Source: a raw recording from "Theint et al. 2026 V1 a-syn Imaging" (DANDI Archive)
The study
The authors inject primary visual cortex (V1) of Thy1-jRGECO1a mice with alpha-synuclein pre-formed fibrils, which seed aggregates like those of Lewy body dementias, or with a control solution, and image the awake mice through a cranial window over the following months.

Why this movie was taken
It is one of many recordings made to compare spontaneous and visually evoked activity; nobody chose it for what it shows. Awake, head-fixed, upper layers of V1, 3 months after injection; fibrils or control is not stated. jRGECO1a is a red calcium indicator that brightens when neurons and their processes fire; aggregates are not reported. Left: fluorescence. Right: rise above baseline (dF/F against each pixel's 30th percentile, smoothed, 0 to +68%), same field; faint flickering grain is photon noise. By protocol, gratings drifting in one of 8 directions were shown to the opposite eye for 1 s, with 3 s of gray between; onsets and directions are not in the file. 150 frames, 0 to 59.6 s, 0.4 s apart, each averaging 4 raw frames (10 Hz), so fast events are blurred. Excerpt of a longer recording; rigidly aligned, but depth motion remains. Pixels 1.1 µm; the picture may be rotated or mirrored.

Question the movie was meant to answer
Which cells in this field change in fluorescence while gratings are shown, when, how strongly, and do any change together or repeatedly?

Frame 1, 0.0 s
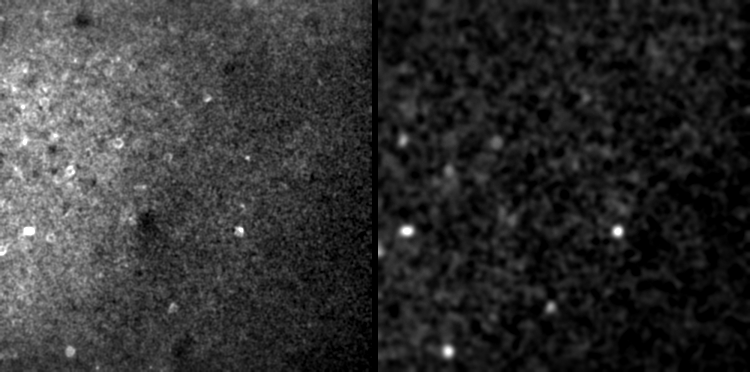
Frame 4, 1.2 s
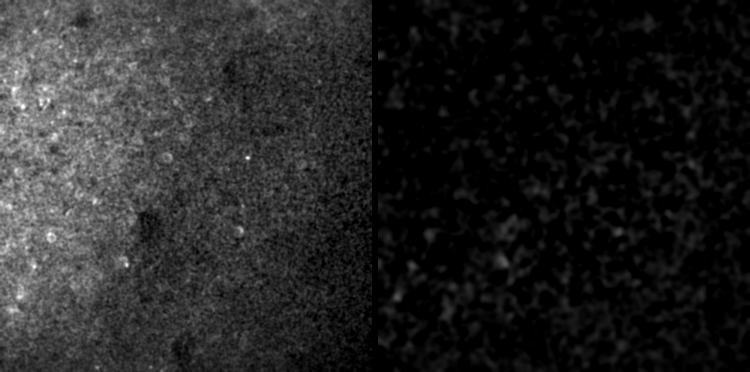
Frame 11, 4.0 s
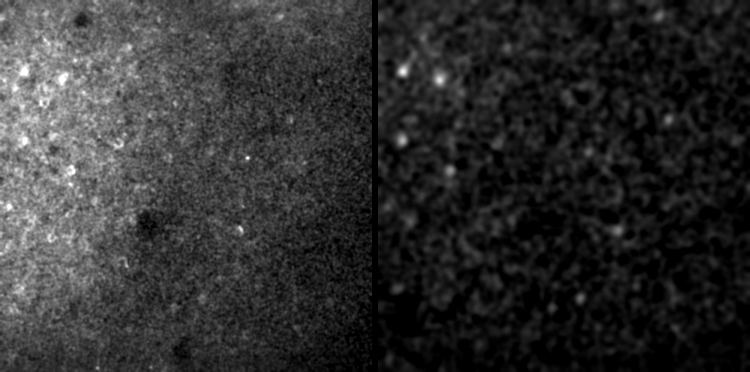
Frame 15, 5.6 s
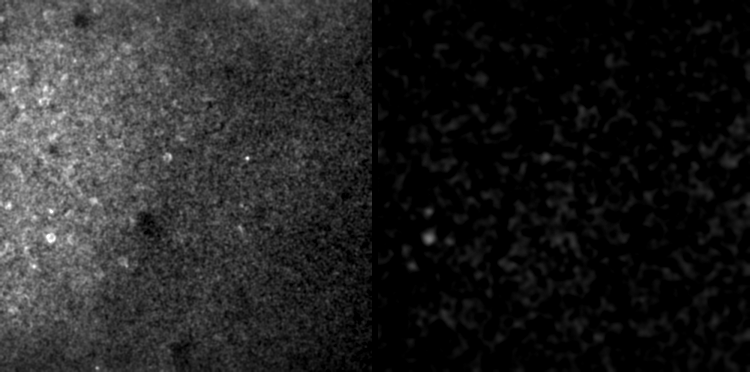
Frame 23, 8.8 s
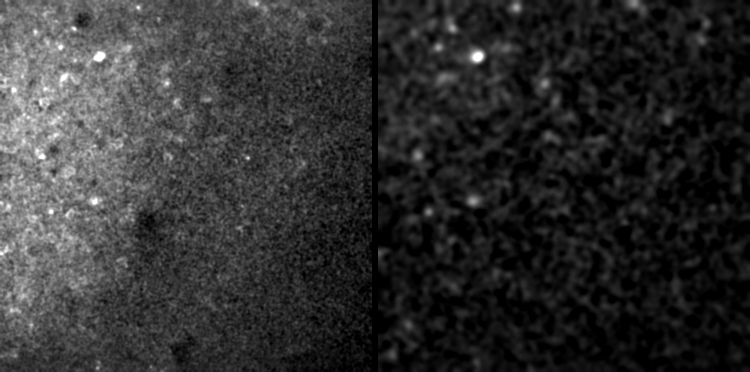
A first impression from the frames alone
The edge soma and distant ring show no joint activity before about 26 s, then return on many cycles: a mid-recording change of regime. The pair rises together at 26, 30, 38, 42, 46 and 58 s (notes; visible at 27.2, 30.0 to 30.8, 38.4 and 42.4 s). Neither stands out in the sampled frames of the first 24 s. If directions repeat every 32 s, its appearances at 38, 42 and 46 s predict earlier ones near 6, 10 and 14 s, yet the frames at 5.6, 6.8, 10.0 and 13.6 s lack the pair. Direction tuning with a fixed order therefore cannot alone explain it. Inference: responsiveness may have been switched on by arousal or locomotion, or the cells may have come into the focal plane. The period when this pair is present largely fills the gap left by the three-cell ensemble, so two cell groups may trade places over tens of seconds.

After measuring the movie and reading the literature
Two grating-driven neurons start responding partway through
Two widely separated neurons in mouse visual cortex respond together to six gratings from 26 s on; before that one is silent and the other only weakly active, a difference that ordinary unreliability of such cells or a slow change of brain state could produce.

The tests that would decide this, the grating log and pupil or running records, cannot be run: they are not in the file. What follows concerns two of 138 sites in one clip.

One neuron cut by the left edge and one ring-shaped neuron at upper right brighten together near 26, 30, 38, 42, 46 and 58 s by roughly 40-70%. They are the most strongly correlated sites in the field (r=0.78). Both are locked to the 4 s stimulus cycle, by a test that finds 46 of 138 sites here but 1 of 301 in the same mouse in darkness. They are therefore grating-driven.

Joint events occur in 0 of 6 trials before 25 s and 6 of 9 after. The ring cell is silent early. The edge cell is not: it has weak transients at 6.8, 10.8 and 20-22 s.

The claim that tuning cannot explain this needs the order to repeat every 32 s. Population patterns do resemble those eight trials later (p=0.002, pair and associates excluded), as in two other grating movies and not in darkness; two further grating movies are not significant. If the order is fixed, the ring cell fails at trials 1-3 though partners 9-11 drive it. The edge cell responds weakly at trials 1, 2 and 5, but not at 3. This favours low early gain over absent preferred stimuli.

Such failures are common: the partner of a strong response fails in 49% of matched trials here and 38-57% in the other grating movies. The step is marginal: trial permutation p=0.046 (ring) and 0.094 (edge), uncorrected, and swapping matched trials p=0.078 each.

Some results point the other way. Change-points at p<0.05 occur in 3 of 11 reliable cells here against 6 of 120 in the other grating movies, though a joint permutation is not significant (p=0.127). With the pair and associates removed, the population pattern still shifts around trial 5-6 (p=0.037); two of four other grating movies do so too. A modest state change, or slow drift, is therefore a serious rival.

Mean activity per trial is flat and (119,142) responds throughout. Focal-plane entry fails, since both bodies are visible before 24 s. Exchange between groups is not demonstrated. Alignment and averaging cannot produce the silence, but excerpting limits it: the clip begins 64.5 s into the recording.

The nearest paper I opened, PMC5030095, shows state-dependent grating responses in a subset of V1 neurons. What remains is one joint onset, cause untested.

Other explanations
1. Shared state change (arousal or running) near 20-25 s, about 25%. For: synchronous start; (11,144) and (18,322) largely join; population pattern shift p=0.037, best split after trial 5, p=0.038 over splits. Against: mean activity per trial is flat; (119,142), sharing many preferred trials, responds throughout (p=0.945); residual jitter does not track either cell (rho 0.20 and 0.10, p=0.47 and 0.71), though it is somewhat higher late (0.28 against 0.23) and high at trials 6-7. Slow drift of any origin could give the pattern shift. No pupil or running record.
2. Direction order alone (random, or non-preferred early), about 15%. For: no log; random order gives 0 of 6 early with 6 of 9 late p=0.017 for one cell before selection. Against: the population repeats at lag 8 trials (p=0.002, pair and associates excluded); also rec_16235809 (0.018) and rec_16236167 (0.012), not the dark movie (0.28); not significant in rec_16236276 (0.27) or rec_16235745 (0.18). A fixed order is likely, not proven.
3. Cells came into focus, about 3%. Against: bodies visible before 24 s, structure unchanged.
4. Two groups trading places, below 5%. Some cells fade, e.g. (24,140) and (97,8) (p=0.015), but (119,142) continues; matched late-minus-early changes exceed +3 in 3 and -3 in 1 of 11 reliable cells. Not demonstrated.
5. Noise, edge or processing artefact, about 1%. Joint events reach z 6-10 in two distant ring-shaped cells. Rigid alignment and 4-frame averaging cannot make one trial set appear and another vanish; averaging can only blur timing. The percentile baseline cannot hide strong early events, which are also absent from the left panel. Excerpting matters: the clip starts 64.5 s into a 150 s recording, so 'first 24 s' is an arbitrary window and the pair may have responded before it.

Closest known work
Nearest opened: PMC5030095 (passages): locomotion changes evoked activity in a subset, 47% of V1 excitatory neurons during gratings. Same: state-dependent grating responses cell by cell. Differs: behaviour measured; no onset of a pair within a minute. Left as new: only one joint onset in one pair.
PMC5289925 (opened in passages): neurons have distinct, stable modulation by locomotion. Differs: two-week stability, no within-recording step.
PMC9481246 (opened in passages): behavioural variability changes similarity of responses to repeated stimuli. Differs: electrode populations with pupil and running.
PMC8376248 (abstract only): stable and transient ensembles in awake mouse V1. Differs: scale of weeks.

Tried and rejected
Focus or drift: rejected. Global brightening: peaks at 29.6 and 44 s do not account for the joint events. Circular-shift step test (ring p=0.09, edge p=0.0): gives the edge cell a stronger result than trial permutation; set aside because slow autocorrelation makes it hard to interpret, but reported as against my reading. A first responsiveness screen gave 4 of 14 change-points at p<0.05 here and 8 of 139 in the other grating movies, but excluded the pair, so a check was rerun with it. Another cell, (0,355), shows a stronger late rise than the pair (p=0.015; swap p=0.031), at the field edge. Lag-4 repetition not significant here (p=0.156). Jitter as cause: no relation. Source paper not available.

